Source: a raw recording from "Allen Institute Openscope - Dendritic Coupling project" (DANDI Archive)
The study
Awake head-fixed mice, free to run on a wheel, watch a screen while a dual-beam two-photon mesoscope records two depths of a visual cortical area at once. The project asks whether coupling between apical dendrites and cell bodies of pyramidal neurons depends on how well visual input matches predictions.

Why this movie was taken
It is one of many recordings, not chosen for what it shows, and may be uneventful. Female mouse 621603 (Rbp4-Cre;Camk2a-tTA;Ai93, 166 days old), anteromedial visual area, sees natural movies in their habitual forward direction. GCaMP6f in layer 5 pyramidal neurons brightens when calcium rises with activity. Left panel: nominal depth 20 µm, aimed at apical dendrites; right: 300 µm, aimed at cell bodies. A bright cell can ghost at the same spot in the other panel (crosstalk). Movies, with 1 s blank screen between: 'worms' 0.7-9.7 s, 'flower' 10.7-19.7 and 20.7-29.8 s, 'worms' 30.8-39.8 s, 'flower' from 40.8 s to the end (44.41 s). Mean running speed was about 1 cm/s in the first 2.2 s, then 0. Recorded at 10.7 Hz; 3 raw frames averaged per frame (160 frames), motion-corrected and denoised by the authors. Contrast is fixed, set separately per panel, gamma 0.7. Scale not recorded; the picture may be rotated or mirrored.

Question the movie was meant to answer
What activity appears in each plane during familiar movies, and does it relate to the stimulus or to the other plane?

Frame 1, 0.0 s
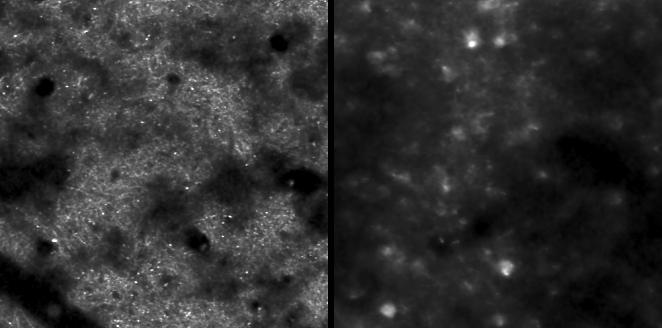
Layer 5 pyramidal neurons span the cortical depth: basal dendrites and soma collect local and feedforward input, while an apical trunk carries a tuft into layer 1, where, in other work, long-range feedback arrives. Spikes can back-propagate up the trunk, and strong tuft input can trigger dendritic calcium spikes that promote bursting. Both open voltage-gated calcium channels, and GCaMP6f reports that calcium, lagging spikes by tens of milliseconds and decaying over hundreds. The experiment asks whether tuft and soma signals move together when familiar movies run in their expected direction.

In the superficial plane, fine neurites form a dense felt with scattered bright points, probably tuft branches cut in cross-section; blood vessels, which lack the indicator, leave the dark holes and the broad band crossing one corner. In the deep plane, a few rounded, soma-sized bodies and short processes stand out from diffuse neuropil, blurred by scattering; the brightest pair lies close together near the top of the close-up.

The mouse is moving slowly and the first movie has not begun. Those bright cells may be active, or may simply express more indicator or hold high resting calcium; one frame cannot separate these. Nor can it link any tuft branch to its soma.

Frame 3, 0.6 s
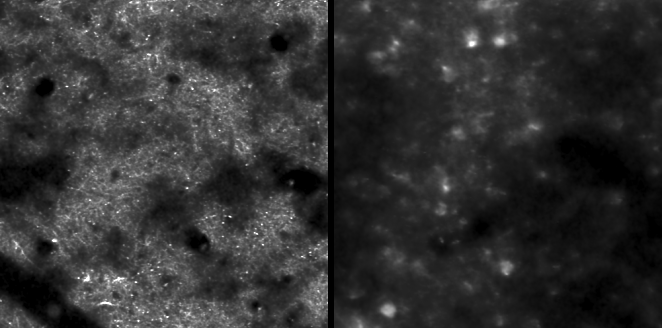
A small group of superficial branches becomes active beside the large vessel: between 0.3 and 0.6 s, several points and short curved segments brighten together while most of the surrounding felt stays steady. They probably belong to one tuft, or a few, in which a back-propagating burst or dendritic calcium spike has raised calcium. No matching bright cell appears at the same spot in the deep plane, so crosstalk is unlikely.

Deep neurons change independently of one another. The right member of the bright pair brightens, as do a few small structures toward one edge and a short process nearer the centre. The left member peaks slightly at 0.3 s and then dims, and a lower soma fades steadily, suggesting decay from earlier activity.

The first movie starts only at about 0.7 s, so this is probably spontaneous or linked to locomotion or arousal. Averaging may just overlap onset, but little visually driven calcium would have accumulated. Shared timing alone does not connect these branches to any deep cell.

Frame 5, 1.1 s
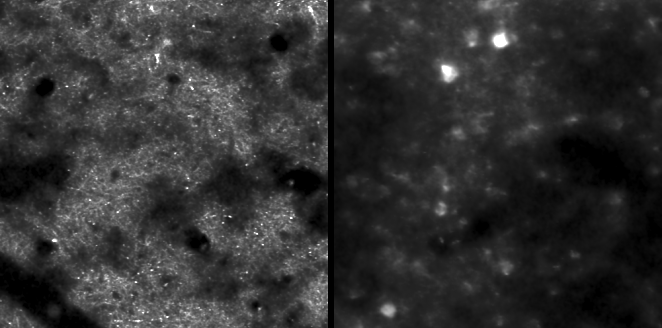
Two layer 5 neurons now show strong somatic calcium rises, one after the other. The right member of the upper pair, already rising before the movie, jumps by 0.8 s and stays bright. A neighbour below and to its left brightens slightly by 0.8 s, then strongly by 1.1 s. Each probably fired a burst of spikes. A fainter ring-shaped neuron above the small, narrow vessel rises from 0.6 s and is brightest at 0.8 s. The second cell's surge follows movie onset, so it may be visually driven, but the ring-shaped neuron started before onset, and one event cannot exclude locomotion or chance. The pair's left member keeps dimming and the short process dims after 0.8 s, so this is not a general gain in excitability.

In the superficial plane, the branches beside the large vessel lose most of their signal by 1.1 s, as expected for calcium clearance after a brief event. Other branches brighten by 0.8 s near the opposite edge, so a different tuft or tufts are probably active. Hazy superficial spots matching the positions of both bright somata are probably crosstalk; the sharper branch just below the upper one is offset and looks genuine, but its parent soma remains unknown.

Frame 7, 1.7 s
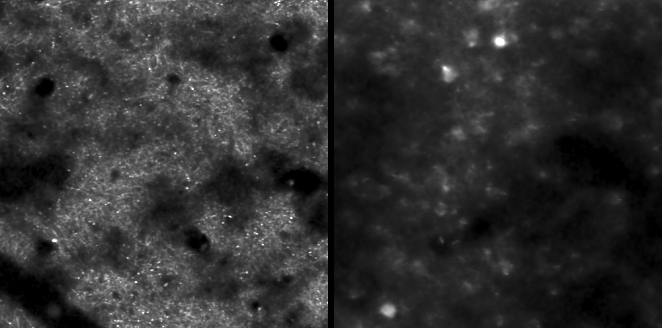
The two strongly active layer 5 neurons are now recovering: their calcium falls steadily from 1.1 to 1.7 s, with no new surge to suggest another large burst. The later-responding lower neighbour dims clearly, most slowly at one corner, perhaps where a proximal dendrite or an overlapping process lies. The right member of the upper pair shrinks to a smaller bright core, but it is still clipped by the display, so its fall is understated. The pair's left member, the lower soma and a process beside the large dark vessel also keep losing calcium left over from earlier activity. Only the soma near the bottom edge holds steady, which argues against a general loss of signal.

In the superficial plane, the branches that lit earlier have largely lost their signal by 1.4 s. The sharp branch fades while the upper soma remains bright, supporting a genuine dendritic signal rather than crosstalk. Thin branches probably clear calcium faster than somata.

The first movie is still running, so any visual drive here was transient, though slow running remains an alternative.

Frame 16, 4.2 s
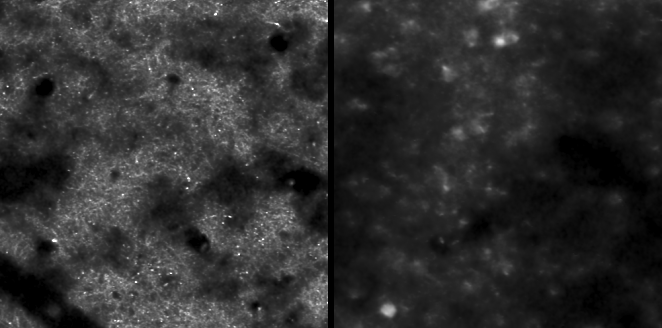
Different layer 5 neurons and tufts now take turns being active, each in a brief episode, while the earlier responders keep recovering. In the superficial plane, several elongated branches light at 2.2 to 2.5 s and clear by 3.4 s. A second group, around the round vessel in another corner, lights at 3.1 s and is fading by 4.2 s. Co-active segments suggest calcium spread through much of a tuft, by back-propagated bursts or dendritic spikes, rather than single-synapse events.

Among deep structures, a neuron near the centre flashes at 2.8 to 3.1 s. Just above the upper pair, a very small body brightens at 3.1 to 3.4 s and a larger one at 3.4 to 3.6 s, the latter in the same frames as a short branch below the round vessel. The two lie far apart, so this is not crosstalk and may be one cell seen at two depths. By 3.9 s the right-hand neighbour of the fading upper soma brightens as a ring, probably because GCaMP6f is excluded from its nucleus. The bottom soma stays bright, so it is probably high in baseline calcium or indicator.

The neuron that flashes at 2.8 s peaks after the branches nearest it, so neither crosstalk nor a simple back-propagated burst fits that pair. The mouse has stopped, so running cannot directly drive the later events, although movie content or arousal could.

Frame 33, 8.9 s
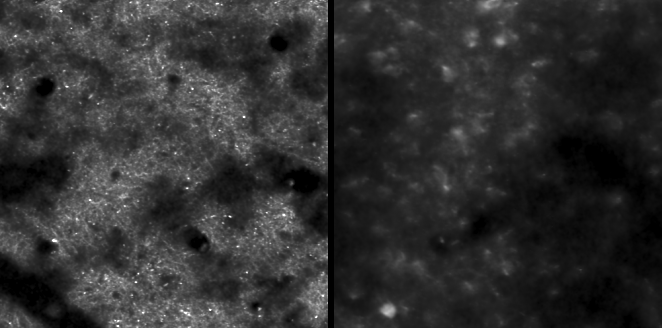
Layer 5 activity becomes sparser, although the first movie is still playing and the mouse is still. In the deep plane, the left member of the upper pair has one clear calcium rise at 5.0 to 5.3 s, strongest at its lower edge, and is mostly back to baseline by 5.6 s, consistent with a short spike burst. A much smaller body just below the pair rises faintly with it. The right-hand partner and the ring-shaped neighbour keep decaying, while a cell near the opposite edge, bright at 3.9 to 4.2 s, is dim by 4.5 s. Later events are smaller: a process beside the deep vessel brightens at 7.8 to 8.1 s and is gone by 8.7 s, when another short process flashes.

In the superficial plane, the branches prominent at 4.2 s lose nearly all their signal within about half a second, and little happens until a short segment near one edge lights at 7.3 s. By 8.9 s, more scattered points are bright, so a few tufts are becoming active again.

The steady bottom soma strengthens the case for high baseline fluorescence. Ongoing visual input evidently does not sustain these cells' firing; selectivity for particular scenes could explain the brief responses, but so could spontaneous activity.

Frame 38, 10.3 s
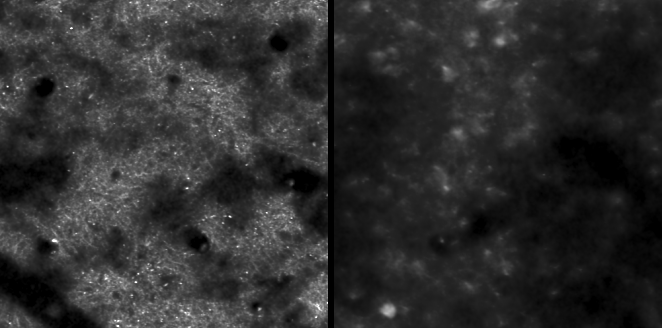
A superficial dendrite has a brief calcium event along much of its visible length, and a small deep structure is active with it. The long, thin branch skirting a vessel lights by 9.5 s, stays bright at 9.8 s and is nearly back to baseline by 10.1 s. Three short branches farther away follow the same course, so all four may belong to one tuft, although no connection is visible. Near-simultaneous calcium along the long branch favours a back-propagating burst or dendritic spike over isolated synaptic input, although each frame is too slow to show direction.

The very small body above the upper pair's right member rises, peaks and falls in the same frames as these branches. It lies well away from them, arguing against crosstalk, and its small size suggests an apical trunk crossing the deep plane, so it is a candidate for the same cell. One coincidence does not prove it, since an edge cell and a central process also peak at 9.8 s. A diffuse lower cluster is active slightly earlier, at 9.2 to 9.5 s.

The branch rise began too early to be driven by the blank screen at 9.7 s. The blank has so far evoked no field-wide rise.

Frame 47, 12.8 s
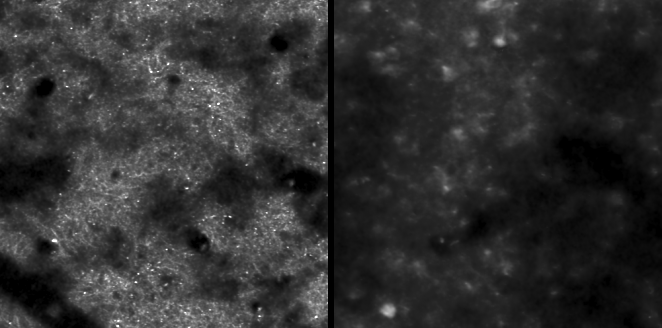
The second movie's onset recruits no broad layer 5 response; small groups of tuft branches become active only 1.6 s or more later. The superficial plane stays quiet through the end of the blank and the first second of "flower". At 12.3 s a short branch beside a small round vessel and a few separate points brighten, then fade by 12.8 s. A compact cluster of points in the central patch begins to rise from 12.3 s and is much brighter by 12.8 s, as is a curved branch near another vessel, so both are still gaining calcium as the interval ends.

Points rising together are probably cross-sections of one tuft or a few, with calcium spread by a back-propagated burst or a dendritic spike.

Deep neurons show no comparable surge: a few small structures flicker at 12.3 to 12.6 s and the bottom soma holds steady. Parent somata may lie outside the imaged plane or field, or back-propagating spikes may not be the cause. Scene-driven input is plausible, but one presentation cannot separate it from spontaneous activity.

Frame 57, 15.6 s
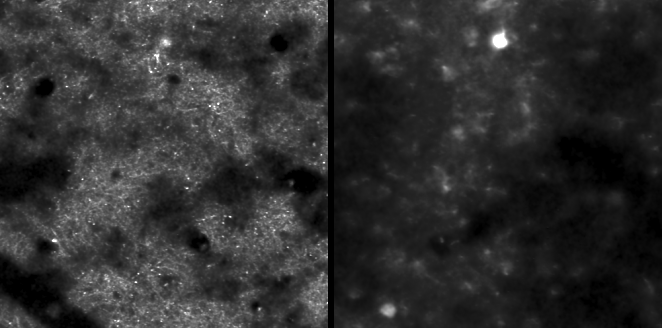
A brief, staggered wave of activity recruits many layer 5 tufts and a few deep cells 2.4 to 3.8 s into "flower". Superficial branches along the lower border light at 13.1 s, joined at 13.4 s by the central patch and one edge in the largest superficial event so far; most clear by 13.7 s. In the deep plane, a ring-shaped neuron beside the large vessel and a cell at the lower edge peak at 13.4 s, a small body near the lower soma at 13.7 s, and two cells beyond the pair's left member at 14.0 to 14.5 s. Shared input could recruit these cells; the mouse is still, so a scene feature or an arousal shift is likelier than running. Epileptiform events reported in some GCaMP6 lines were not seen in mice of this genotype with intact Cre control (PMC5604087), making them an unlikely cause.

The right member of the upper pair begins rising at 13.4 s, peaks at about 14.0 s, partly recovers, then surges again at 15.6 s, probably from two bursts. The sharp superficial branch beside its crosstalk spot brightens in both episodes and weakens between them, as it also rose near 1 s. This repeated pairing makes it a good candidate for that neuron's tuft. The curved branch lit at 12.8 s is a separate segment just below, so it does not show tuft input leading the burst.

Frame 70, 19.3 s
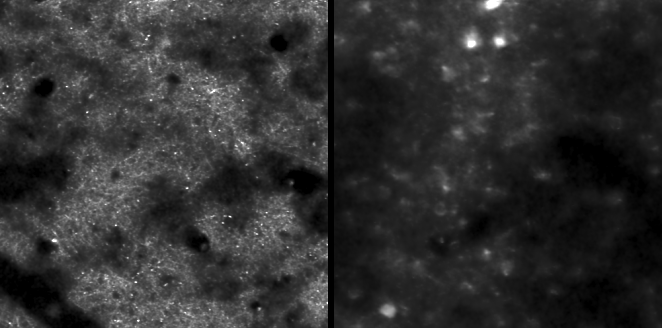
Layer 5 passes through a lull, then a second cluster of activity arrives late in "flower". From 15.9 to 18.4 s the upper pair's right member recovers with no new surge. Its candidate tuft branch has largely faded by 16.2 to 16.8 s, well ahead of the soma, so their pairing survives another decay but remains unproven. A cell cut by the top edge of the deep plane fires twice: its calcium jumps at 17.9 s, loses more than half of that gain by 18.4 s, then climbs higher at 19.0 s. A short process flashes with its first burst and is nearly gone by 18.7 s.

At 19.0 s the pair's left member fires abruptly, again strongest at its lower edge, and peaks at 19.3 s. The much smaller body just below the pair rises with it, and so do separate superficial points, two of them in the central patch. Points near the left member's position are slightly offset, so they look dendritic rather than crosstalk. The left member, the small body and some of these points also rose at 5.0 s, so they may belong to one cell or share input. The left member fired during "worms" too, so it is not exclusive to either movie; the repeat of "flower" will test scene-locking.

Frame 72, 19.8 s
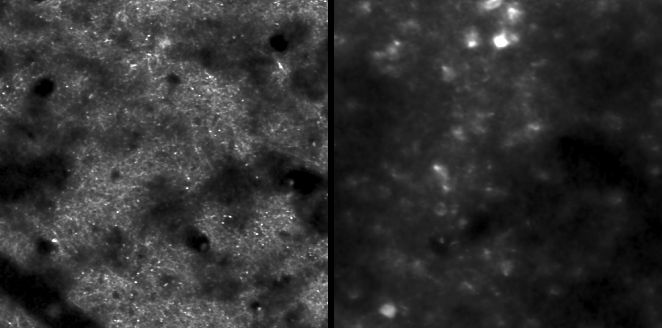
The late-"flower" wave passes from one group of layer 5 neurons to another rather than ending together. The upper pair's left member and the top-edge cell, the leaders at 19.3 s, are already losing calcium. The right member grows by 19.6 s, then surges by 19.8 s, joined by its ring-shaped neighbour and a cell just above, probably from near-simultaneous spike bursts. A central process and a small body farther across are also bright by 19.8 s.

In the superficial plane, the central-patch branches fade while the short branch below a round vessel lights strongly by 19.8 s, in step with the cell just above the pair. These two also rose together at 3.4 s, and they lie far apart, so crosstalk is excluded and the repeat makes a tuft-parent link plausible. The sharp branch below the right member's hazy crosstalk spot, by contrast, barely brightens although its supposed soma is surging, which weakens that pairing.

"Flower" ends at about 19.7 s. The 19.6 s rises hint that recruitment began before the screen went blank, but an offset response could contribute to the later surge.

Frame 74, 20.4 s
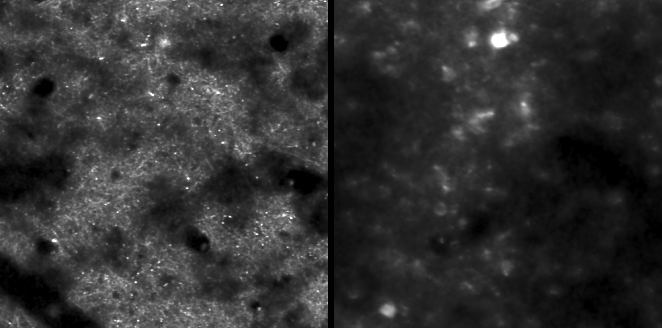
Layer 5 activity continues into the blank screen, again passing between cells. The upper pair's right member gains calcium to 20.1 s and is held there at 20.4 s, its clipped area spreading, so it probably fired further spikes after the 19.8 s burst. Its ring-shaped neighbour is brightest at 20.1 s and then weakens, while the left member, the cell above and the process beside the dark vessel decay. An elongated central process strengthens at each step, and a small body to its right appears abruptly at 20.4 s.

In the superficial plane, the branch below the round vessel loses much of its signal by 20.1 s, a brief event. The right member's candidate branch stays close to baseline although its soma reaches its highest calcium so far. That fits somatic spikes that invade the tuft poorly; in V1 layer 5 cells about 40% of somatic calcium events fail to reach the distal tuft (PMC6974354), though mostly the smaller ones. It also fits a mistaken pairing. A few separate short segments brighten at 20.4 s, in step with the small body.

The late body could be an offset response, since it rises about 0.7 s after the movie ends; the central process began earlier, so visual offset cannot explain its start.

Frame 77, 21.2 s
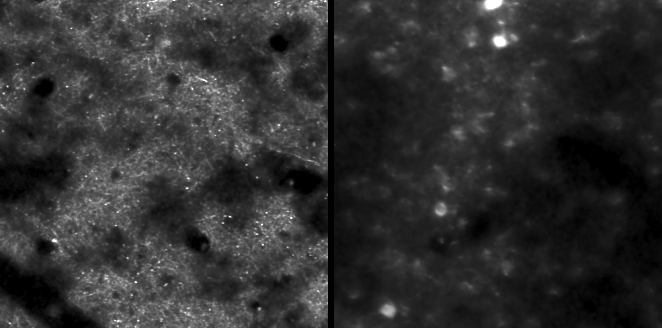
Layer 5 activity passes to a different set of cells around the start of the repeated "flower" at 20.7 s. The ring-shaped neuron above the small, narrow vessel brightens at 20.9 s and peaks at 21.2 s, while the top-edge cell climbs from 20.9 s and surges into clipping at 21.2 s, probably a strong new burst. A thin branched process farther across also rises from 20.9 s. The right member is slowly recovering; the central process drops by 20.7 s, and the body beside it fades from 20.9 s.

In the superficial plane, the long thin branch skirting a vessel and the same three short branches that lit with it at 9.5 s light together again at 20.9 s. The very small body above the upper pair's right member rises with them, as it also did then. The repeat of the whole set makes it probable that these branches form one tuft and that the small deep body is its trunk. This event came at the end of "worms" before and at the start of "flower" now, so it is not tied to one scene.

Onset drive is plausible, but neither the ring neuron nor this tuft responded when "flower" first began; the ring neuron last fired near 0.8 s, as "worms" began. That argues against scene-locking, leaving a generic onset response, arousal or spontaneous activity open.

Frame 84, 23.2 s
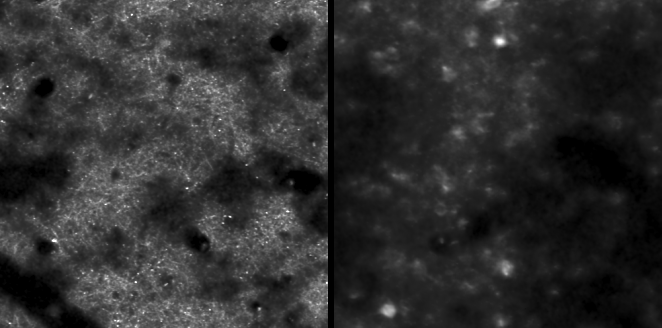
Layer 5 is mostly recovering during the first seconds of the repeated "flower", with brief new events on top. The ring-shaped neuron above the small, narrow vessel is nearly dark by 21.8 s. The top-edge cell declines more gradually from its clipped peak and is dim by 23.2 s, while the upper pair's right member also shrinks without a new surge. The ring-shaped neuron beside the large deep vessel rises at 21.5 s, peaks at 21.8 s and is nearly gone by 22.3 s, consistent with a short burst. It fired 2.7 s into the first "flower" but about 1 s into this one, and the branches that lit with it before stay dark, so neither scene-locking nor that pairing is supported.

In the superficial plane, the earlier branches fade by 21.5 to 21.8 s, then a few points in the central patch flash at 21.8 s. The much smaller body below the upper pair flashes in the same frames, as it did with several of these points at 19.3 s, which again suggests trunk and tuft of one cell.

The lower soma and a bottom-edge cell brighten together at 23.2 s, 2.5 s into the movie. The lower soma was silent at this point in the first "flower", so this is not a repeat of that wave, and broad recruitment has not appeared.

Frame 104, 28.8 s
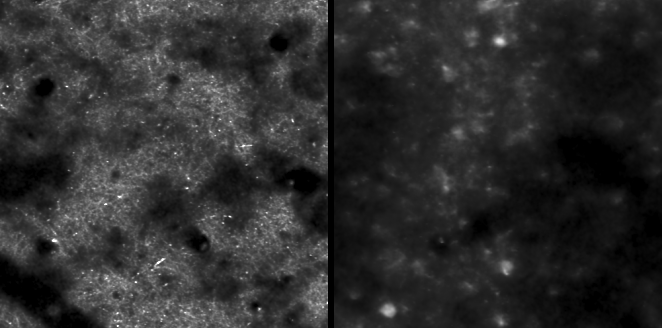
Individual layer 5 neurons and tufts take brief, staggered turns while "flower" continues. At 24.3 to 24.6 s many superficial branches light together, including several elongated ones that lit together at 2.2 to 2.5 s in "worms", so at least one tuft is recruited under both movies. A deep cell beyond the pair's left member surges at the same time, but it was quiet in the earlier episode, so it is an unlikely parent of those branches. The upper pair's right member surges into clipping by 25.1 s and decays from 25.7 s; its candidate branch stays dark throughout. At 25.7 to 26.0 s a soma above the steady bottom cell and two other small structures are active.

The lower soma and a bottom-edge cell rise together again at 26.5 and 27.7 s, peaking at 27.9 s, so they probably share input. A ring-like neuron across the field joins at 27.9 to 28.2 s, and the much smaller body below the upper pair flashes at 28.2 s with its usual superficial points. From 28.2 to 28.8 s four well-separated superficial branches light together, probably one tuft. They follow the 27.9 s somatic peaks and match none in position, so crosstalk and simple back-propagation from those bursts both fit poorly.

None of this repeats the first showing's wave cell for cell, and the right member's surge comes at a different time, so scene-locking finds little support.

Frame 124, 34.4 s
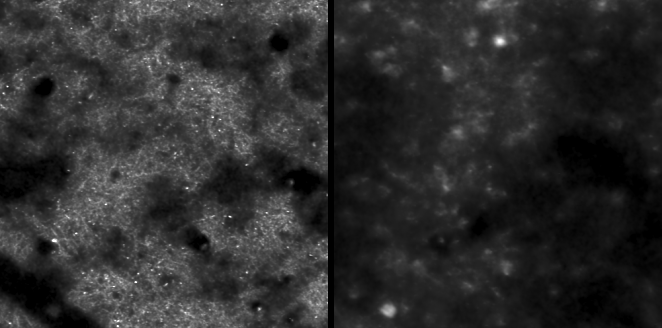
One layer 5 neuron dominates this interval with repeated calcium surges. The upper pair's right member has a smaller rise at 29.3 s, surges into clipping by 30.7 s, falls through 32.4 s, surges again at 33.5 s and is decaying by 34.4 s, probably from separate spike bursts. The 30.7 s surge starts at 30.4 s, before the returning "worms" could drive it; the 33.5 s surge, 2.7 s into the movie, has no counterpart in the first showing. Intrinsic or arousal-related firing therefore fits better than scene-locking.

Elsewhere, a soma near the centre flashes at 32.4 s. At 33.5 to 33.8 s an elongated process, a cell at the deep plane's upper border and, weakly, the lower soma rise; the bottom-edge cell does not join, so the lower two can fire apart.

The four superficial branches active at 28.8 s dim, then relight together at 30.4 to 30.7 s, supporting a single tuft. They stay dark at 33.5 s, so the right member is unlikely to be their parent. Its own candidate, the sharp branch, stays near baseline through both surges, while a neighbouring short branch is brightest at 32.4 s, when the soma is dim. These surges therefore either fail to invade the tuft or the pairing is wrong.

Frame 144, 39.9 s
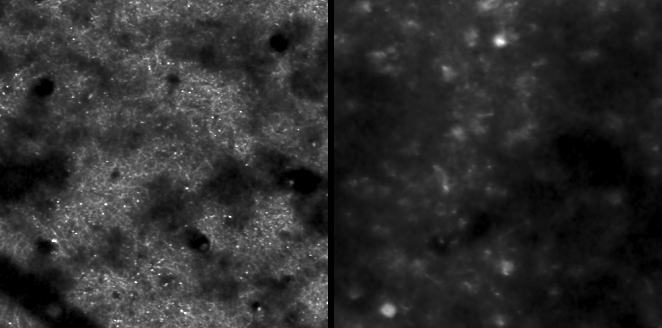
Layer 5 is mostly quiet through the middle of the second "worms", with fewer tuft events than in the first showing, then a few cells fire as it ends. At 35.2 to 35.5 s four short superficial branches light together on the large vessel's side of the field, and a soma-like body in the upper deep plane brightens in the same frames. All but a fading trace in the body is gone by 36.0 s. Their positions differ, so crosstalk is unlikely; the body is a candidate parent, but one coincidence cannot show it. Another deep soma flashes alone at 36.6 s. The upper pair's right member decays to about 38 s.

At 38.5 s the lower soma brightens abruptly together with the bottom-edge cell; both peak at 38.8 s and are already fading by 39.1 s, consistent with short bursts. They also rose together at 23.2, 26.8 and 27.9 s during "flower". Repeats across different movies favour shared input or a common network state over one scene. A sharp superficial point near the border brightens with the lower soma here and in its earlier large burst, so it may be part of that cell's tuft.

The right member rises again, modestly, from 39.7 s and is brighter by 39.9 s. It started by the movie's end at 39.8 s, so an offset response is unlikely.

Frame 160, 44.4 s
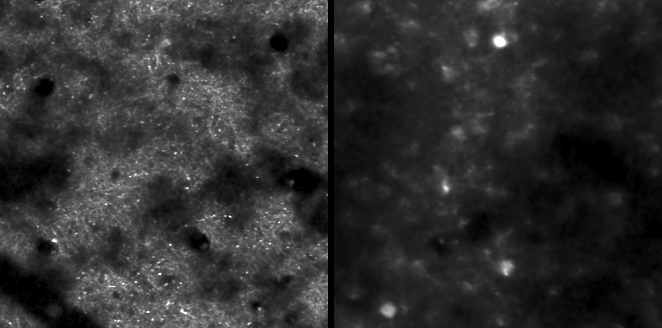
Individual layer 5 neurons again take turns, and the third "flower" onset at 40.8 s brings no broad surge. The upper pair's left member rises alone at 41.1 s and fades by 41.6 s. The right member recovers, climbs from 43.0 s, clips by 43.9 s and is already falling at 44.4 s, probably after renewed bursting. The lower soma decays until 43.0 s, surges by 43.6 s and is falling at 44.4 s, while the central process brightens at its lower end at 44.1 s.

The lower soma's surge starts about 2.5 s into "flower", matching its rise in the second showing, and the right member's rise resembles its first-showing timing. This modestly revives scene-locking, but the lower soma was silent in the first showing and both cells also fired at other times. The bottom-edge cell does not visibly join, so the lower two are not always coupled.

The four superficial branches that lit together at 28.2 and 30.4 s do so again at 43.3 s, peaking just before the lower soma. One lies near its position, but they lit at 30.4 s without it and stayed dark in its 38.8 s burst, so they probably belong to another cell. The sharp branch below the right member's crosstalk haze brightens with its soma at 43.9 to 44.1 s, the first time since 15.6 s that this pairing clearly holds.

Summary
Layer 5 pyramidal neurons link deep somata to apical tufts near the surface. GCaMP6f reports calcium entering either compartment during somatic bursts, back-propagating spikes or dendritic spikes.

Throughout the movie, activity was sparse and staggered: groups of tuft branches and single deep neurons lit briefly, then recovered. Two neighbouring deep cells surged at 0.8-1.1 s as "worms" began. Different cells and branches then took turns through 4.2 s, and activity thinned until about 8.7 s.

A broad tuft wave came at 13.1-13.4 s, with deep cells following to 14.5 s, and a second cluster at 19.0-21.2 s, around the end of the first "flower" and the start of the second. In it, the left member of the upper pair and the top-edge cell led, and the right member followed. Many branches lit again at 24.3 s. The right member surged repeatedly, last at 43.9-44.1 s. A lower soma was active at the start, then silent until 23.2 s, and fired again at 26.8, 27.9, 38.8 and 43.6 s. Neither movie onsets nor blanks recruited the whole field. The second "worms" evoked much less superficial activity than the first.

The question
Partly. The movie shows what activity appears: brief events in separate branches and scattered points superficially, and sparse, often larger somatic rises in the deep plane.

A stimulus relation is not established. Activity in the second showing of either movie resembled the first no more than chance time shifts would give. The lower soma rose about 2.5 s into the second and third "flower" (23.2, 43.3 s), but not in the first, and it fired at other times. At least one tuft lit under both movies (2.2-2.5 s in "worms", 24.3 s in "flower").

Some structures in the two planes did rise together repeatedly, at well-separated positions that exclude crosstalk: a very small deep body with the long branch and three short ones (9.5, 20.9 s); the cell above the upper pair with a branch below a round vessel (3.4, 19.8 s); and another small deep body with scattered points (5.0, 19.3, 21.8, 28.2 s). Their onsets agreed to about one frame, more closely than shifted traces would. The sharp branch below the right member's crosstalk spot was less faithful: it lit at about 1, 14, 15.6 and 44.1 s, but barely at 20 s and not clearly at 25.1, 30.7 or 33.5 s. No trunk was traced, so parentage remains unproven. The mouse was still after about 2.2 s, so running cannot explain later events.

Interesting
1. The small deep bodies that rose with superficial branches were about a third as wide as the brightest soma, so they are probably apical trunks of deeper cells. Conversely, four branches lit together at 28.2, 30.4 and 43.3 s with no consistent deep partner, and may belong to a cell whose trunk and soma lie outside the deep plane. In other work, nearly all tuft events in V1 layer 5 were also seen at the soma, while about 40% of somatic events failed to reach the tuft (PMC6974354). Confidence is moderate for the pairings, low for anatomy. Tracing trunks through a z-stack would test it.

2. The lower soma and a bottom-edge cell rose together at 23.2, 26.8 and 27.9 s ("flower") and 38.8 s ("worms"), but the lower soma rose alone at 33.8 and 43.6 s. They probably share input or a network state without being one cell. Confidence is moderate. Correlating them across long sessions, with pupil size as an arousal measure, would test it.

3. The bottom soma stayed bright and evenly filled throughout, while active neighbours sometimes appeared as rings. It may have indicator in its nucleus or high resting calcium. The steadiness is clear; the cause is a guess. Post-hoc staining of the indicator with a nuclear marker, and lifetime imaging of a calcium dye, would separate these.

